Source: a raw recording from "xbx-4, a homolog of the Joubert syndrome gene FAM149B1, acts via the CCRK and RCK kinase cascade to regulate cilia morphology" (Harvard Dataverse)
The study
The authors study XBX-4, the worm homolog of the Joubert syndrome protein FAM149B1, in sensory cilia. The deposit holds live time-lapses of GFP-tagged XBX-4 in AWA, amphid and phasmid cilia, in wild type and in mutants of dyf-18 (the worm CCRK kinase), with kymographs and particle velocities. It includes recordings used for kymographs and others filed as not moving or discarded, so movement should not be assumed.

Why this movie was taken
It is one of the wild-type AWA recordings. It shows a live worm's head, imaged at the cilia of the AWA olfactory neuron. Grey is XBX-4::GFP, expressed from a gpa-4-derived AWA promoter (promoter and tag order inferred from the file name); dendrites and autofluorescence may also appear. Single plane, one channel, 512 x 512 px, 0.133 µm per pixel; 207 frames, 0.262 s apart, 0 to 54.1 s. Each frame averages 3 raw frames, blurring faster events. Contrast is fixed (gamma 0.7), bright spots may clip, and bleaching is uncorrected. The stack was probably motion-aligned, so black edges, jumps or rotations can be artefacts. No stimulus is recorded; age, immobilisation and orientation are unknown.

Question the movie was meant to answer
How is XBX-4::GFP distributed in wild-type AWA cilia, and does any of the signal move over time, and if so where, in which direction and how fast?

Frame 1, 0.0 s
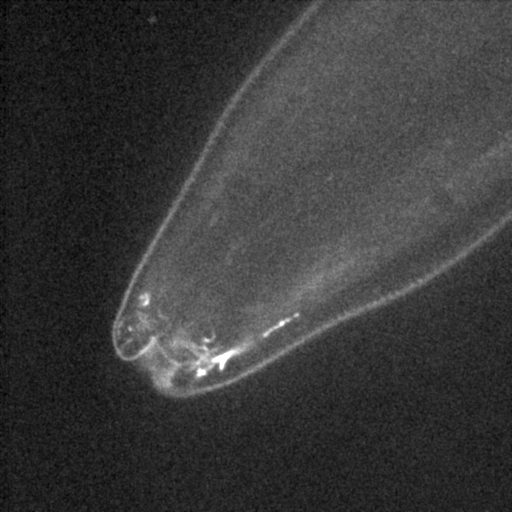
The head of a live worm is filmed at its nose, where the AWA olfactory neurons send dendrites forward and end each one in a cilium. AWA cilia are known from other work to branch elaborately, with their far ends embedded in glia, giving odour receptors a large membrane area. Cilia make no protein of their own, so kinesin-2 motors carry cargo outward in intraflagellar transport (IFT) trains and dynein brings it back, typically at about 0.5 to 1.5 µm/s. In AWA, IFT has been seen in the primary stalk and only very rarely in the thin branches [PMC11593760]. XBX-4 is the homolog of a Joubert syndrome protein and is studied here alongside the CCRK kinase DYF-18. The recording tests whether XBX-4::GFP rides such trains or stays put.

At the start, XBX-4::GFP is strongly uneven. It is concentrated in a forked structure roughly 9 µm behind the nose, probably the proximal AWA cilium (its base or primary stalk) and first branches, with a bright spot just ahead and fainter filaments reaching toward the nose. Further back, a beaded line about 5 µm long lies along the expected dendrite path. It could be distal dendrite carrying clustered protein, or a process running back from the ciliary base beside the dendrite. A weaker group across the nose may belong to the other AWA. The cuticle and tissue glow is probably autofluorescence. One frame cannot show whether any bead moves.

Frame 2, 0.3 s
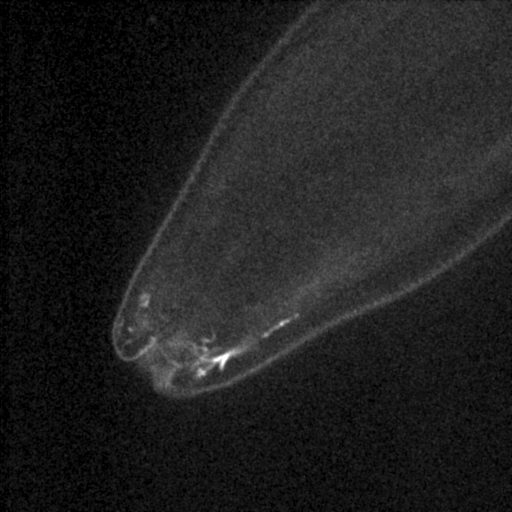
XBX-4::GFP keeps the same arrangement over this quarter second: the probable ciliary base and its fork, the spot ahead of it, the fine branches and the beaded line behind all hold their places. IFT at 0.5 to 1.5 µm/s would carry cargo only about 0.13 to 0.4 µm in this time, or one to three pixels. The brightest bead and both ends of the beaded line stay within roughly one pixel, so they show no fast run, but slow transport or a pause remains possible. Faint trains inside the bright fork could also go unseen.

The dimming is probably not loss of XBX-4 from the cilium, because cuticle, tissue and the area outside the worm darken too; a change in illumination or early bleaching is likelier. With less glare, the fork's stem tapers back toward the beaded line, which modestly supports the idea that both belong to one AWA dendrite and cilium.

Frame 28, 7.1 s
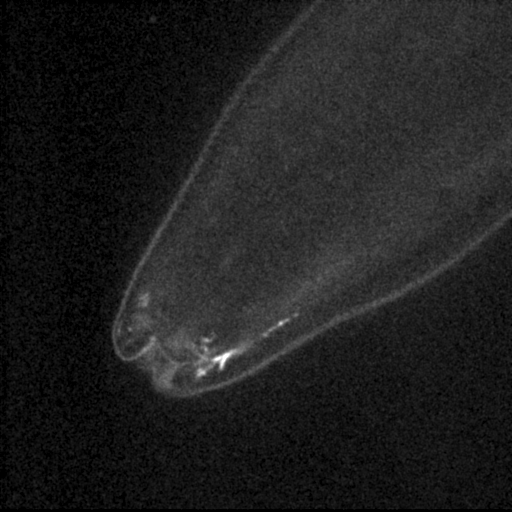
The AWA neuron holds most of its XBX-4::GFP in fixed places over these 6.8 s. The forked structure, probably the proximal cilium and first branches, keeps its shape and stays by far the richest site. In the beaded line behind it, the brightest bead and both ends remain within about a pixel. At 0.5 to 1.5 µm/s, a continuously moving train would have covered 3.4 to 10 µm, so these beads are not such trains; they are probably protein anchored or held in a long pause.

A small fraction probably does move. From about 5.8 s, a faint extra brightness leaves the rear bead and advances toward the fork, reaching the brightest bead at about 7.1 s: some 2.5 µm at roughly 2 µm/s. That is faster than typical IFT and, if real, would fit a vesicle or small cluster carried toward the cilium. It is only a fraction as bright as the beads, so a shift of focus along the line is not excluded.

The fine branches beside the fork change too: a curled filament breaks into separate spots and partly re-forms. With no trackable direction, thin processes tilting through the focal plane are likelier than XBX-4 shifting along them.

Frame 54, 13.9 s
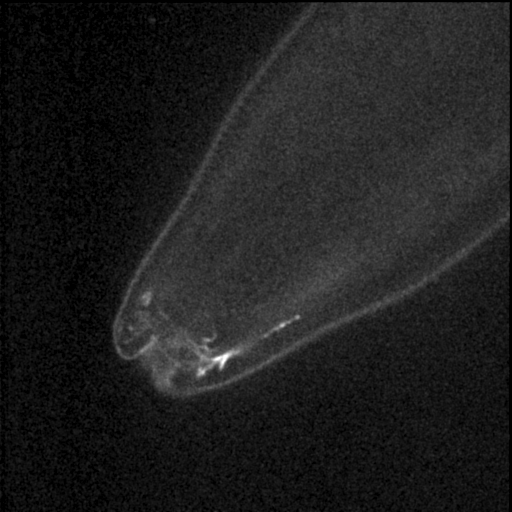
The AWA neuron still keeps its main XBX-4::GFP pools in place. The fork and the spot ahead of it hold their shape, and the beaded line behind keeps its length, with beads displaced by no more than about three pixels over 6.8 s. That makes nearly 14 s without a sustained run by the main beads, strengthening the case that this protein is anchored or only slowly exchanging.

The faint brightness that reached the brightest bead continues forward in the first second, arriving at the front bead by about 8.1 s. Its whole course is about 5 µm in 2.3 s, or some 2.2 µm/s toward the cilium. This is the best candidate so far for moving XBX-4, though it rests on one weak track.

The worm also bends its head slightly: behind the fork, both body walls swing toward the near side by about 0.6 to 0.8 µm, then begin to return. The curled filament becomes continuous again, and thin strands toward the nose grow clearer, as does the group across the nose. The bead at the line's rear end brightens, as it had flickered earlier. Because separate structures sharpen while the head bends, movement through the focal plane is likelier than XBX-4 being delivered to the branches.

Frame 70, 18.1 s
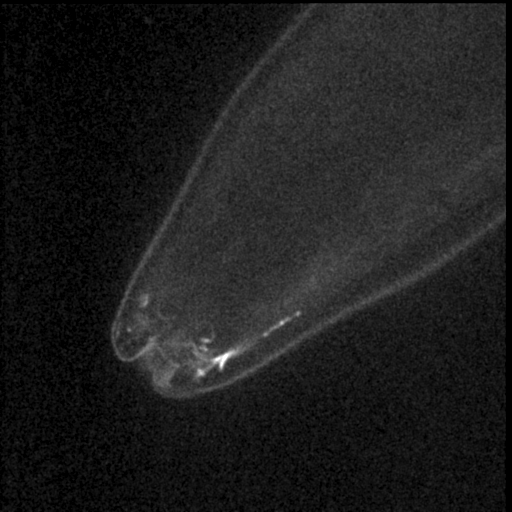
The AWA neuron still holds its main XBX-4::GFP pools in place while the head around them bends back the other way. The fork and the spot ahead of it keep their form. Behind the fork, both body walls swing toward the far side by up to about 8 pixels (1.1 µm), and the beads swing the same way by one to four pixels, most at the rear. In the last half second the rear bead also moves about two pixels rearward and the line lengthens by about as much. A train running at 0.5 to 1.5 µm/s would have travelled about 2 to 6 µm along it. Beads that follow the adjacent wall fit tissue carrying anchored or paused protein better than motors hauling it. Muscle activity is the probable cause, although motion alignment could add to the shift.

The curled filament beside the fork again separates into short pieces, and the strands toward the nose fade. Since this filament has already broken up and re-formed, fine branches moving in and out of focus remain likelier than XBX-4 leaving them. Faint, brief transport is still not ruled out.

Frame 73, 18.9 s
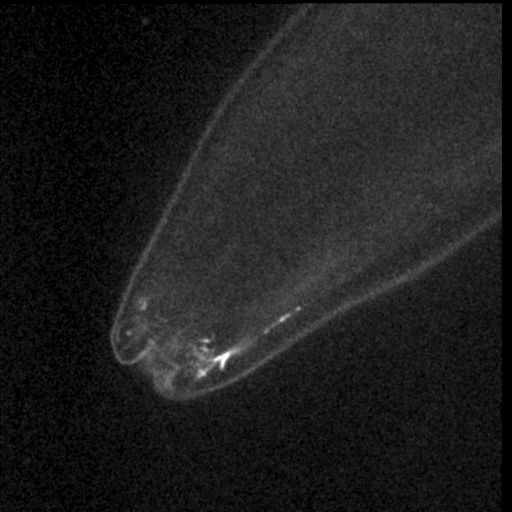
The worm's head keeps bending, and the AWA neuron's XBX-4::GFP is carried along with it. The beads behind the fork swing progressively by about three to five pixels, again most at the rear, while the adjacent body wall moves with them. Structures across the nose shift the opposite way, as expected for a pivot near the fork, though motion alignment may set where that pivot appears. Head muscle activity is the probable cause.

The beads also draw away from the fork, the front one by about 1.5 pixels and the rear one by about 2.5, so the line ends about a pixel longer. The alignment meanwhile corrects a rearward drift of the whole head, so a dendrite stretched by the retraction explains this better than retrograde transport. A train at 0.5 to 1.5 µm/s would cover roughly 0.4 to 1.2 µm, or three to nine pixels; slow rearward movement within that range cannot be separated from stretch here.

The curled filament loses its loop and leaves separate spots. Coming during the bend, this suggests branches leaving focus rather than XBX-4 leaving the branches.

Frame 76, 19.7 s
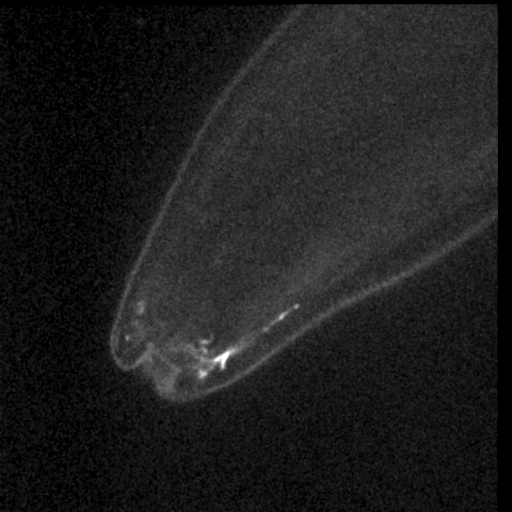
The worm's head goes on bending and drawing back, carrying the AWA neuron and its XBX-4::GFP with it. The beads behind the fork swing another two to three pixels in the same direction, again most at the rear, while the body outline moves with them and structures on the far side of the nose shift the opposite way. The alignment corrects a further rearward shift of the whole head of about 4 pixels (0.5 µm). Because the alignment holds the fork still, distances within the neuron are the better evidence: spacing along the beaded line, and from the brightest bead to the fork, changes by no more than about a pixel. Continuous IFT would cover three to nine pixels, so these beads again look anchored or paused, though slow or faint transport could be missed.

The curled filament regains its hook within about half a second, and strands toward the nose sharpen. Such quick recovery at the same site, without a particle seen arriving, favours branches returning to focus over XBX-4 refilling them.

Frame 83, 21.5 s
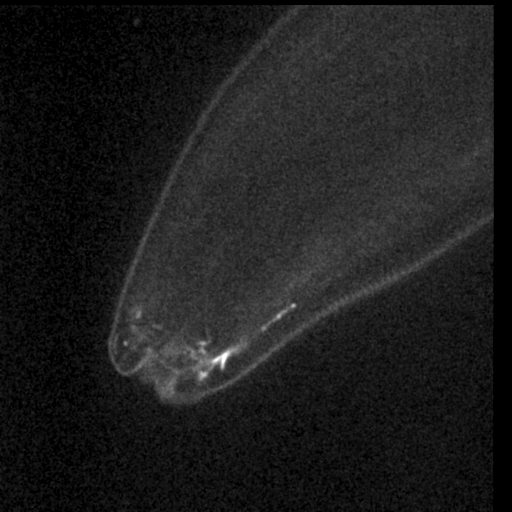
The worm's head keeps deforming, and the AWA neuron's XBX-4::GFP moves with its tissue. The presumed other AWA, across the nose, shifts about 5 pixels (0.6 to 0.7 µm) relative to the fork, toward the nose tip and the near side, together with the nearby lip outline; most of this comes in the first 0.8 s, and then the movement slows. Behind the fork, the rear bead closes on it by about 2 pixels and the front bead by less than one, so the line shortens by about a pixel. Continuous IFT would have carried them 7 to 20 pixels. A dendrite recoiling from its recent stretch, or slight tilt, explains this better than transport, although creep of about 0.1 µm/s cannot be excluded.

The curled filament persists at first, then loses much of its hook, while short strands appear near the group across the nose. Coming with the movement, this again suggests branches crossing the focal plane. The middle bead no longer dominates its line as strongly, but it has no trackable departure, so this does not show that XBX-4 left it.

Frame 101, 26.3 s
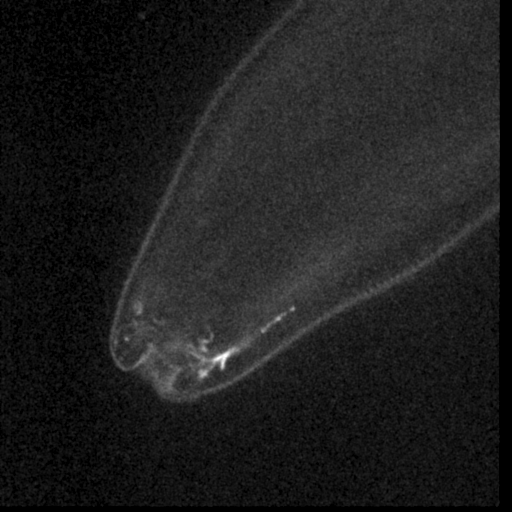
The worm's head appears to be partly undoing its earlier bend, carrying both sets of XBX-4::GFP structures with it. The beads behind the fork swing back toward the near side in step with the adjacent body wall, by about four pixels at the rear and two at the front, mostly in the last 2 to 3 s. The presumed other AWA and its lip retreat from the nose tip by roughly four pixels, reversing much of their previous shift. The alignment also corrects a noseward return of the whole head of about 11 pixels (1.5 µm). Relaxing or alternating head muscle is a probable cause.

Through this reversal, the beaded line keeps its length to within about a pixel and lies only two to three pixels closer to the fork. Continuous IFT would cover 18 to 54 pixels, so sustained movement of these beads again finds no support. The slight approach, coming as the head returns, could be elastic recoil, tilt or very slow creep; faint trains remain possible.

The curled filament regains its hook and neighbouring strands sharpen as the head moves, again favouring branches returning to focus over fresh delivery of XBX-4.

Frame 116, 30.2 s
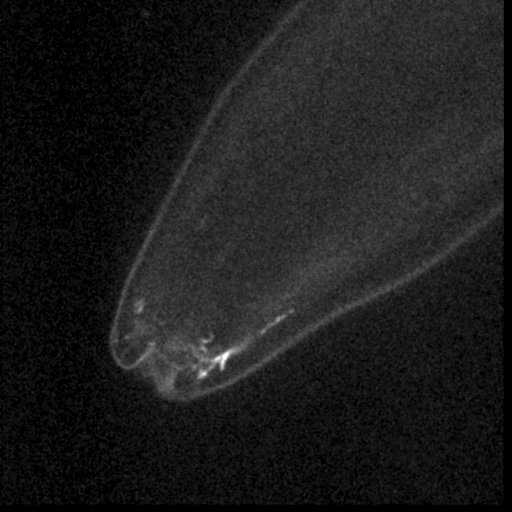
The AWA neuron still keeps its main XBX-4::GFP pools in place as the worm's head goes on easing back from its bend. The beaded line behind the fork drifts only about another two pixels toward the near side, with the adjacent body wall. Its rear end comes about two pixels (0.3 µm) closer to the fork while its front end hardly moves, so the line shortens by some 6%. Continuous IFT would have carried a particle roughly 15 to 44 pixels, so the line as a whole again looks anchored or paused, and recoil or tilt is the likelier cause of the shortening.

Within the line, however, the beads become less distinct and join into a more continuous streak. XBX-4 could be spreading or making short moves between beads, but no particle can be followed. A slight tilt or focus change is likelier, because faint texture deeper in the head appears, strands near the nose sharpen, and the presumed other AWA's spots change together.

The curled filament persists, with a changed hook, and the fork remains richest. Thus most visible XBX-4 appears stably held, while faint or short-range transport remains unresolved.

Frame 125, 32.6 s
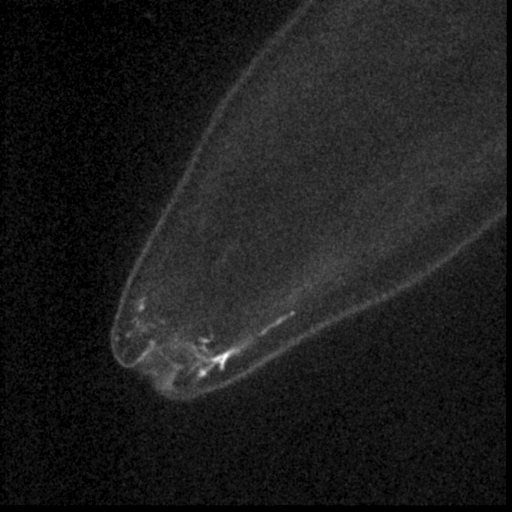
The worm's head makes another small movement, and the AWA neuron's main XBX-4::GFP pools stay with their tissue. The rear end of the line behind the fork drifts about two pixels toward the nearby body wall, while the line keeps its length to within about a pixel or two. A continuously moving train would have covered roughly 9 to 27 pixels (1.2 to 3.5 µm), so the ends still look anchored or paused.

The line is smoother, with a compact bead at its rear end, and a faint thread now almost joins it to the fork. This strengthens the idea of one continuous dendrite and cilium, though a smooth streak would also hide short-range XBX-4 movement between beads.

The curled filament loses much of its hook as more spots and strands appear in the presumed other AWA. A dark, rounded outline also emerges deeper in the head, so a slight focus shift explains these changes better than XBX-4 redistributing within both neurons at once.

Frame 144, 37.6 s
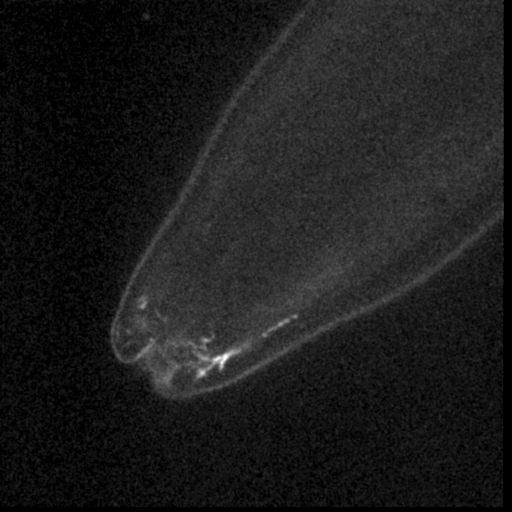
The worm's head continues the slow turn it began in the mid-20s, and the AWA neuron's main XBX-4::GFP pools move with it. The line behind the fork swings about two to three pixels toward the near side, in step with the adjacent body wall, while the lip across the nose retreats by about four. The far body wall also shifts inward by about seven, so head movement, probably muscle-driven, explains this better than cargo moving in one cilium. The line gains at most a pixel or two of distance from the fork and keeps its length; continuous IFT would cover roughly 19 to 56 pixels.

Within the line, the smooth streak resolves again into beads, with a gap isolating the rear one in the last 1 to 2 s. XBX-4 may have made short local moves, but no bead can be followed leaving or arriving. Because the deeper dark outline fades and strands near the nose change too, refocusing is likelier. The beads were probably blurred earlier rather than dispersed, although small exchange between them remains possible.

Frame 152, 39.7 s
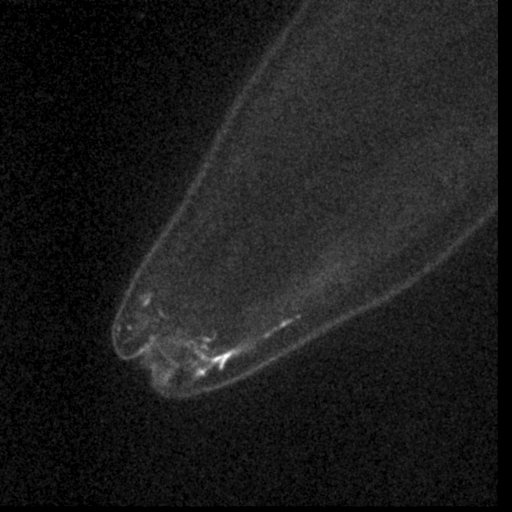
The worm's head keeps deforming, and the AWA neuron's main XBX-4::GFP pools again move with its tissue. The line behind the fork shifts rearward, by about one pixel at its front end and two to three at its rear (0.1 to 0.4 µm), so it lengthens by one to two pixels. Continuous IFT would cover roughly 8 to 24 pixels. The alignment has to correct a larger rearward drift of the whole head, about 0.6 µm, and the presumed other AWA draws back by about four pixels with the lip following. The far body wall dents inward as the near wall behind the neuron swings toward the far side. Slight head retraction and bending, probably muscle-driven, therefore explains the beads' shift and stretch better than retrograde transport.

Within the line, a middle bead stands out more by the end, but it varies over the interval and cannot be followed as a travelling particle. Short local exchange of XBX-4 remains possible. The curled filament also changes outline while the fork stays richest, again consistent with small focus shifts around anchored or paused protein.

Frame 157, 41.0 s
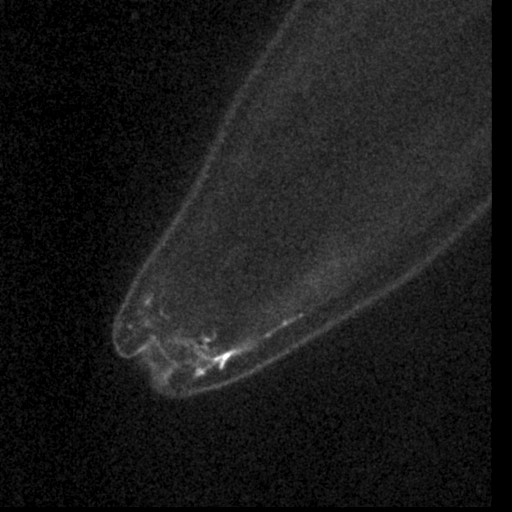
The worm bends its head more strongly, and the AWA neuron's main XBX-4::GFP pools follow the tissue. With the fork held steady by alignment, both body walls behind it shift steadily toward the far side. The near wall moves by up to about 10 pixels (1.3 µm) at the rear of the view, and the far wall turns slightly concave. Contraction of far-side body-wall muscle is the probable cause.

The beads draw rearward by about two to four pixels, slightly more at the back end, so the line lengthens by perhaps a pixel. Continuous IFT would cover 5 to 15 pixels, and here the beads keep their order and near-equal spacing. Slight stretching or straightening of the dendrite along the bend therefore fits better than retrograde transport, although slow rearward creep at 0.2 to 0.4 µm/s is not excluded.

The middle bead that stood out earlier is now weaker, with no particle seen leaving, while the curled filament's hook sharpens. This mixed change again favours refocusing over net loss of XBX-4.

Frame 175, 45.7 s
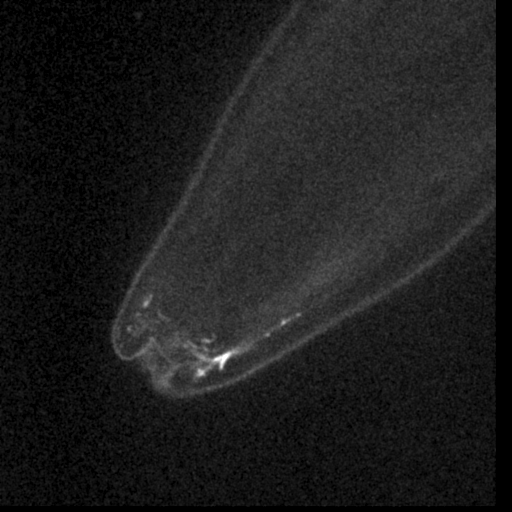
The worm's head partly undoes its far-side bend, and the AWA neuron's main XBX-4::GFP pools stay with their tissue. The far body wall loses part of its concavity and moves outward by about five pixels, mostly in the last 1 to 2 s, when the alignment also corrects a slight noseward shift of the head. The near wall at the rear of the view also moves outward by about five, so the two walls widen apart; a change in head shape or focal depth probably adds to muscle relaxation.

The front and middle beads stay within about a pixel or two of their places, whereas continuous IFT would cover 18 to 53 pixels. The rear bead comes about 1.5 pixels closer to the front one, and to the fork, undoing the previous slight stretch. Dendrite recoil or tilt is likelier than slow anterograde movement, though a short local step remains possible.

The middle bead brightens again without a visible arrival. The hook breaks into strokes while the presumed other AWA gains clearer spots, again favouring refocusing over XBX-4 delivery.

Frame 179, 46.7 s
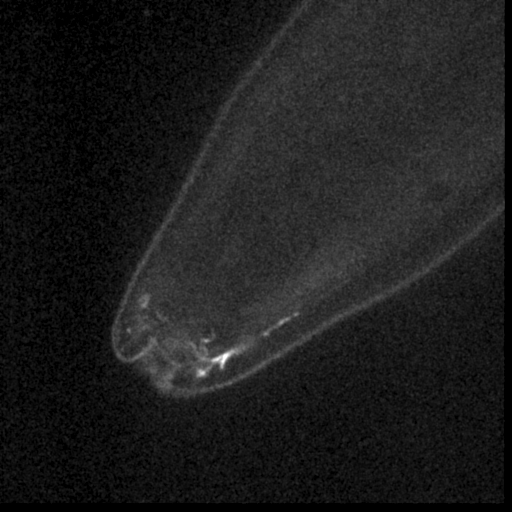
The worm pushes its head noseward while largely undoing its far-side bend, and the AWA neuron's main XBX-4::GFP pools travel with it. The alignment corrects a steady advance of about 9 pixels (1.2 µm in 1 s). That is within the IFT speed range, so without correction this head movement could pass for transport. The far wall moves back outward by about four pixels to near its starting line, while the near wall behind the neuron swings outward by five to seven. Relaxation of far-side muscle, near-side contraction, or both are probable causes.

Relative to the fork, the ends of the beaded line move only about one or two pixels closer, whereas continuous IFT would cover 4 to 11. The middle bead smooths into a streak within about half a second. Short XBX-4 moves could do this, but a dark patch shows deeper in the head and the curled hook sharpens. A similar dark outline accompanied the smooth line at 32.6 s, strengthening the focus explanation.

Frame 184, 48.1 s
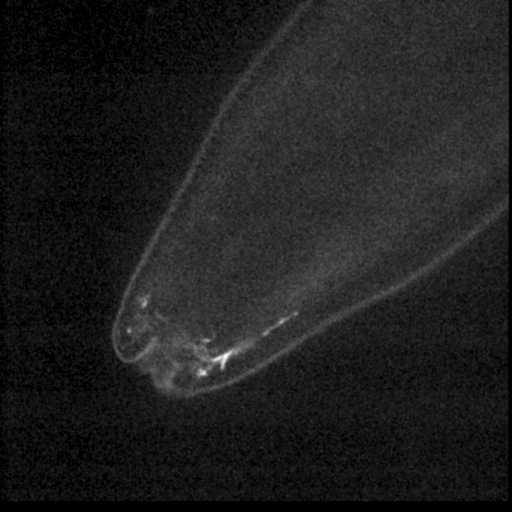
The worm's head keeps advancing noseward but more slowly, and the AWA neuron's main XBX-4::GFP pools again travel with it. The alignment corrects about 4 pixels (0.6 µm) over 1.4 s, less than half the previous speed. The near wall behind the neuron now holds almost still while the far wall moves outward by about another 2.5 pixels, so the recovery from the far-side bend is nearly over.

Relative to the fork, both ends of the beaded line stay within about a pixel, whereas continuous IFT would cover 5 to 16.

The streak resolves into beads, with the middle one distinct again in its old place and no particle seen arriving. Meanwhile the deeper dark patch fades, the curled hook breaks up and the presumed other AWA's spots sharpen. Structures in both neurons changing together favours the focus explanation over XBX-4 redistribution. Short local exchange or faint trains could still be missed.

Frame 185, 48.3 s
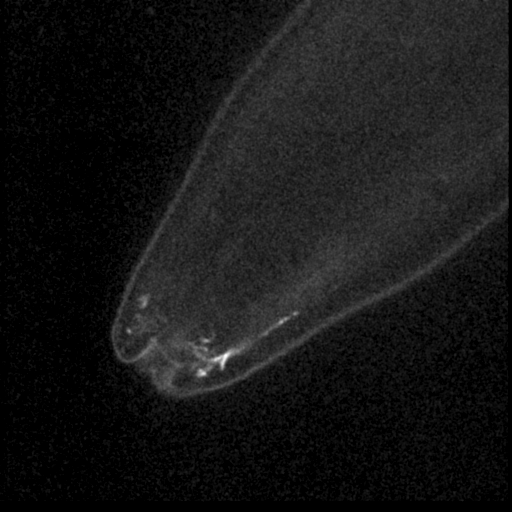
The AWA neuron shows no resolvable redistribution of XBX-4::GFP over this single quarter second. The middle and rear beads behind the fork stay within about a pixel of their places, and so does the adjacent body wall, so the head's recent bending has no visible continuation here. This is a weak test on its own: IFT at 0.5 to 1.5 µm/s would carry cargo only 0.13 to 0.4 µm, or one to three pixels, so slow transport could go unseen.

The front of the beaded line looks smoother and joins the fork through a fainter thread, while the curled filament's strokes differ slightly. Both have flickered this way before, and no particle is seen moving, so a small focus change is likelier than XBX-4 spreading. The glow dims by a similar amount outside the worm, in its tissue and at the fork, rather than in proportion to their brightness. That points to a brief drop in camera background, not to loss of XBX-4 from the cilium or weaker illumination.

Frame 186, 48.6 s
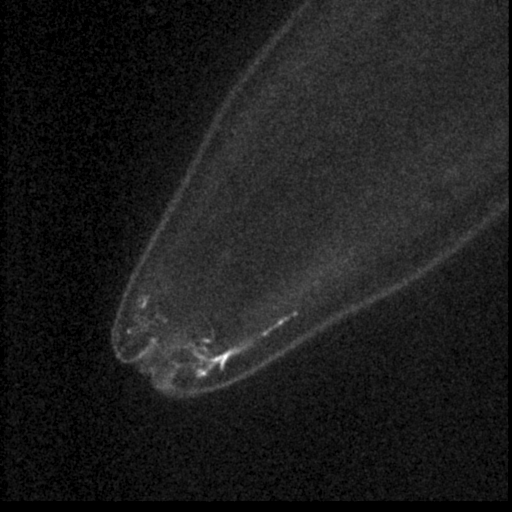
The AWA neuron again shows no resolvable transport of XBX-4::GFP in this quarter second. The middle and rear beads behind the fork stay within about a pixel of their places, while IFT at 0.5 to 1.5 µm/s would carry cargo one to three pixels, so slow movement remains untested. The adjacent body wall shifts by no more than a pixel or two, so the head is nearly still.

The front of the line, smooth a moment ago, resolves into a distinct bead, and its thread to the fork thins. A short local gathering of XBX-4 could do this, but no particle is seen arriving. Fine arcs beside the fork and spots in the presumed other AWA sharpen at the same time, so a small focus change affecting both neurons is likelier.

The glow returns by a similar amount in the tissue, at the fork and outside the worm, so its dimming reflected camera background, not loss of XBX-4.

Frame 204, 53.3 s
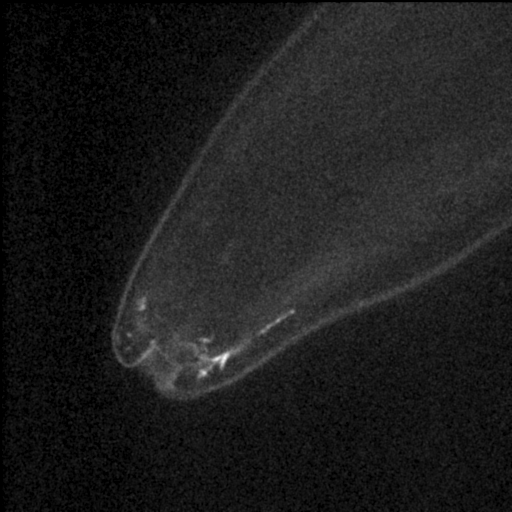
The worm's head bends sharply toward the near side, and the AWA neuron's main XBX-4::GFP pools stay with their tissue. After about 3 s with little change, both rear body walls swing toward the near side by roughly 10 to 15 pixels (up to 2 µm), mostly within the last 1.6 s. The near wall dips inward beside the neuron by about four pixels and flares behind it, so near-side muscle contraction is the probable cause. The alignment also corrects a head shift of about 2 µm that is mostly sideways, toward the far side, with only a slight retraction.

The beads move inward with the adjacent wall by about two or three pixels. Their line keeps its length and its distance from the fork to within one or two pixels, whereas continuous IFT would cover 18 to 53. Anchored or paused protein still fits best.

The line becomes smoother, its middle bead less distinct, as the curled filament breaks into spots. Tilt or refocusing during the bend is likelier than XBX-4 spreading, though short local exchange and faint trains remain unresolved.

